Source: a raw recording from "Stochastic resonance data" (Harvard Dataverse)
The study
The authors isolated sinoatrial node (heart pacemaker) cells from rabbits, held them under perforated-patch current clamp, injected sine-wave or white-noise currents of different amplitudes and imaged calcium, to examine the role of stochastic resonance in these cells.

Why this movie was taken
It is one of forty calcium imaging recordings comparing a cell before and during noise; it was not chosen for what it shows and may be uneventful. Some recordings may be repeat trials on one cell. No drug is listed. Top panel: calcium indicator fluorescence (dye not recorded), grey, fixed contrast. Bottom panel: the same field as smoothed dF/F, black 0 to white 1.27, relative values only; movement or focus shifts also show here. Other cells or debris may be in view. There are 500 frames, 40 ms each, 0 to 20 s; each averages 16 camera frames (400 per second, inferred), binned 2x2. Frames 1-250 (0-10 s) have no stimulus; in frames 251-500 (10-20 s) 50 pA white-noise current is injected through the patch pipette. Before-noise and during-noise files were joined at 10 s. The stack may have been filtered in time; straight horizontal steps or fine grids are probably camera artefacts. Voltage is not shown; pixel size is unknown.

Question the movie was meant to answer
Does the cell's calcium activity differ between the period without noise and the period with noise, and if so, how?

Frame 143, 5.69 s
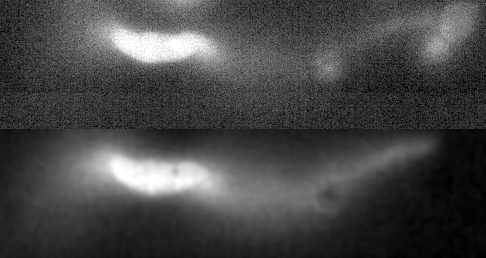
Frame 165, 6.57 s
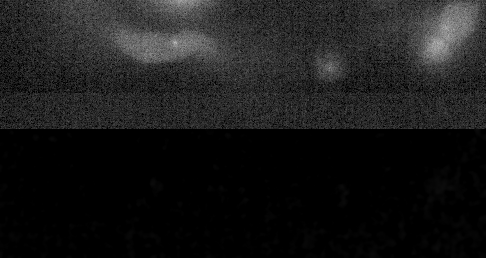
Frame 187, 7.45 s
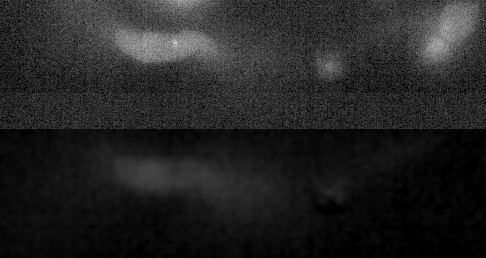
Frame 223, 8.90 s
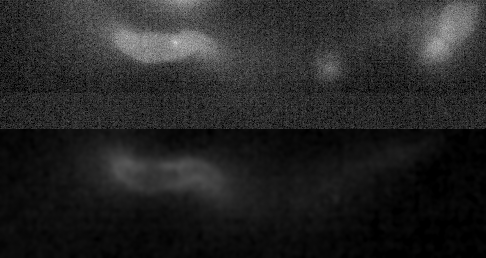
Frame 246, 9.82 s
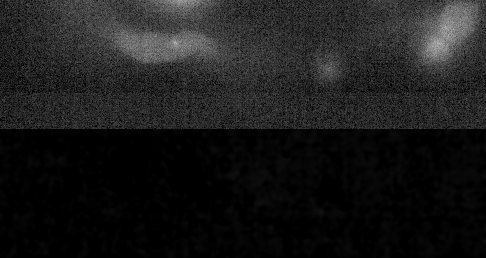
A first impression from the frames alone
The extension appears to keep an unbroken strong-weak alternation for about 11 beats while the body's alternation fades. Seen: relative to the body, the extension looks prominent in sampled frames of every other beat (5.13, 6.25, 7.41, 8.54, 9.70, 10.82 s) and dim or absent in the beats between (5.69, 6.85, 7.98, 9.14, 10.26 s). Frames at 9.14, 9.70 and 10.26 s are each about 0.24 s after their upstrokes, yet only 9.70 s retains extension signal; 10.82 s is later in its beat and still retains it. The notes found body beats nearly equal around 7 s. Inference: one region keeps period-2 calcium alternans while another loses it and returns with the opposite phase. The change from out-of-phase to in-phase alternation may therefore predate the noise rather than be caused by it. Subcellular discordant alternans is known in other cardiac cells; sustained alternans at a spontaneous, nearly regular sinoatrial rhythm deserves testing. Caveats: several frames differ in beat phase, the extension is out of focus, body light may spill into it, and parity across the joined files at 10 s may be coincidence.

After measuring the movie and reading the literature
Part of a pacemaker cell alternates against the rest
In one spontaneously beating heart pacemaker cell, before any noise was applied, one blurred segment gave its larger calcium pulses on the beats when the left end gave its smaller ones, for about 14 beats in a row, and the two first moved together at the first beat of the noise file.

What could not be tested comes first. Voltage, store load and the identity of the blurred segment are unavailable, and the opposite phase itself fails an autocorrelation-aware test (p = 0.16 one-sided), because any two alternating signals must be in or out of step. This is one event in one cell.

What is seen is solid. A pacemaker cell usually releases much the same calcium at each beat along its length. In this cell, before noise and at intervals of about 550 ms (SD 25 ms), the blurred extension beside the body gave a large, then a small transient, reversing at 15 of 15 possible beats (p = 0.001). The left end did the reverse: 13 of 13 steps were opposite over beats 5-18. The left body's own alternation faded near 7 s, as the reader said, though the far left end only weakened.

The pattern is not simply two ends. The inner process beyond the extension follows the left end (14 of 16 steps), so one segment is out of step with its neighbours. It is position-dependent: moving the measuring box 15 px reduces the count to 11-13 of 15. The right body does not alternate significantly. Beats 2-5 do not show the opposition, and the whole-cell signal still alternates by 6.5%, so the regions do not cancel.

Camera averaging and slow baselines could not make this, and raw and dF/F panels agree. Stray body light would have made the extension copy the body. The speck moves less than a pixel. Blur could mix overlapping cells, so a second coupled cell is the main rival.

I infer a local store or refractoriness memory, called spatially discordant calcium alternans. It is untested here.

One inference of the reader fails: the change to in-phase does not precede the noise. Regions first agree at frame 252, the first noise-file beat, and agree for 7 of 7 steps (beats 19-26). Later, opposite domains reappear (beats 27-34), so even the noise file is mixed. A single transition at a join cannot show cause.

Of two other testable movies none shows antiphase; 615 alternates regionally in phase, and a branch in 604 alternates on its own.

The source paper's passages I read do not mention it. The nearest paper opened, PMC9855423, describes out-of-phase subcellular alternans in paced atrial cells. What is left as new is a self-paced sinoatrial cell. The next test is the unbinned data with voltage, with repeat trials on more cells.

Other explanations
1. More than one coupled cell in the blurred field: the opposed segment may belong to a different cell. For: sign changes along the axis, out of focus, similar branch in 604. Against: continuous structure and near-simultaneous upstrokes, neither of which excludes coupling. The opposed segment lies between two in-phase stretches, which a simple two-cell end-to-end arrangement does not predict, but overlapping cells could. Probability 0.2.
2. Alternating cycle length acting oppositely on two regions. For: weak alternation of intervals before beats 12-17 (527, 555, 522, 566, 515, 555 ms) and extension versus next interval r = 0.57. Against: preceding interval r 0.14 and 0.05. Probability 0.08.
3. Movement, focus or glare. For: the debris centroid shifts 1-2 px at each beat (brightness from the cell may cause this), and the process shows edge-like signs in the map; focus was not measured independently. Against: speck sub-pixel; glare would make the extension copy the body, and subtracting 10-20% of the body increases the alternation (the correction assumes a fixed fraction and becomes unstable at 30%). Probability 0.06.
4. Chance. Against: 15 of 15 reversals, p = 0.001; best region chosen by the reader, so mildly optimistic. Probability 0.01.
Switch to in-phase: noise, spontaneous change, or a difference between the two files; not separable from one transition.

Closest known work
PMC9855423 (opened; nearest): rabbit atrial myocytes under electrical pacing have longitudinally graded calcium alternans and subcellular regions that alternate out of phase. Same: antiphase regions. Differs: atrial, paced. Left as new: a self-paced sinoatrial cell near 1.8 Hz, in one cell.
PMC7561267 (opened): model of concordant and discordant period-2 release in paced cells; cites experiments in cardiac myocytes. Its discordant patterns under positive global feedback give a steady global signal; here the whole-cell signal still alternates by about 6.5%, so that condition is not met fully.
PMC3695077 (opened): rabbit sinoatrial cells, local release timing sets cycle length; no alternans in the passages searched.
PMC4313601 (opened): rabbit sinoatrial calcium cycling; no match for alternans.
PMC3390356 (not opened, abstract opening only): title reports cycle-length oscillation giving transient discordant then steady concordant alternans in heart tissue.

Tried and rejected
- The reader's idea that the change to in-phase predates the noise: not supported; steps are opposite through beat 18 and first agree at beat 19, frame 252.
- My own first wording, 'the two ends alternate oppositely and cancel': withdrawn. The inner process follows the left end, and the whole-cell signal still alternates, 6.5% RMS, lag-1 -0.66, p = 0.004.
- My own permutation p = 0.008 for antiphase: ignores that both signals alternate; replaced by the surrogate test, p = 0.16 one-sided.
- Local diastolic calcium as predictor: r from -0.46 to +0.24, inconsistent.
- Fixed-delay ratios (0.24 s): unstable denominators; integrals used.
- Processing as the cause: each frame averages all 16 camera frames, so there are no sampling gaps; temporal filtering cannot create 550 ms opposite alternation; raw and dF/F panels agree. The running baseline is slow and cannot make it. 8-bit saturation (up to 30% of body pixels in raw) can flatten body peaks and distorts body values, but does not affect the dim extension; a two-dimensional blurred projection can mix depths or overlapping cells, which is the one way the raw data could mislead.
- Last phase-reversal search was refused.

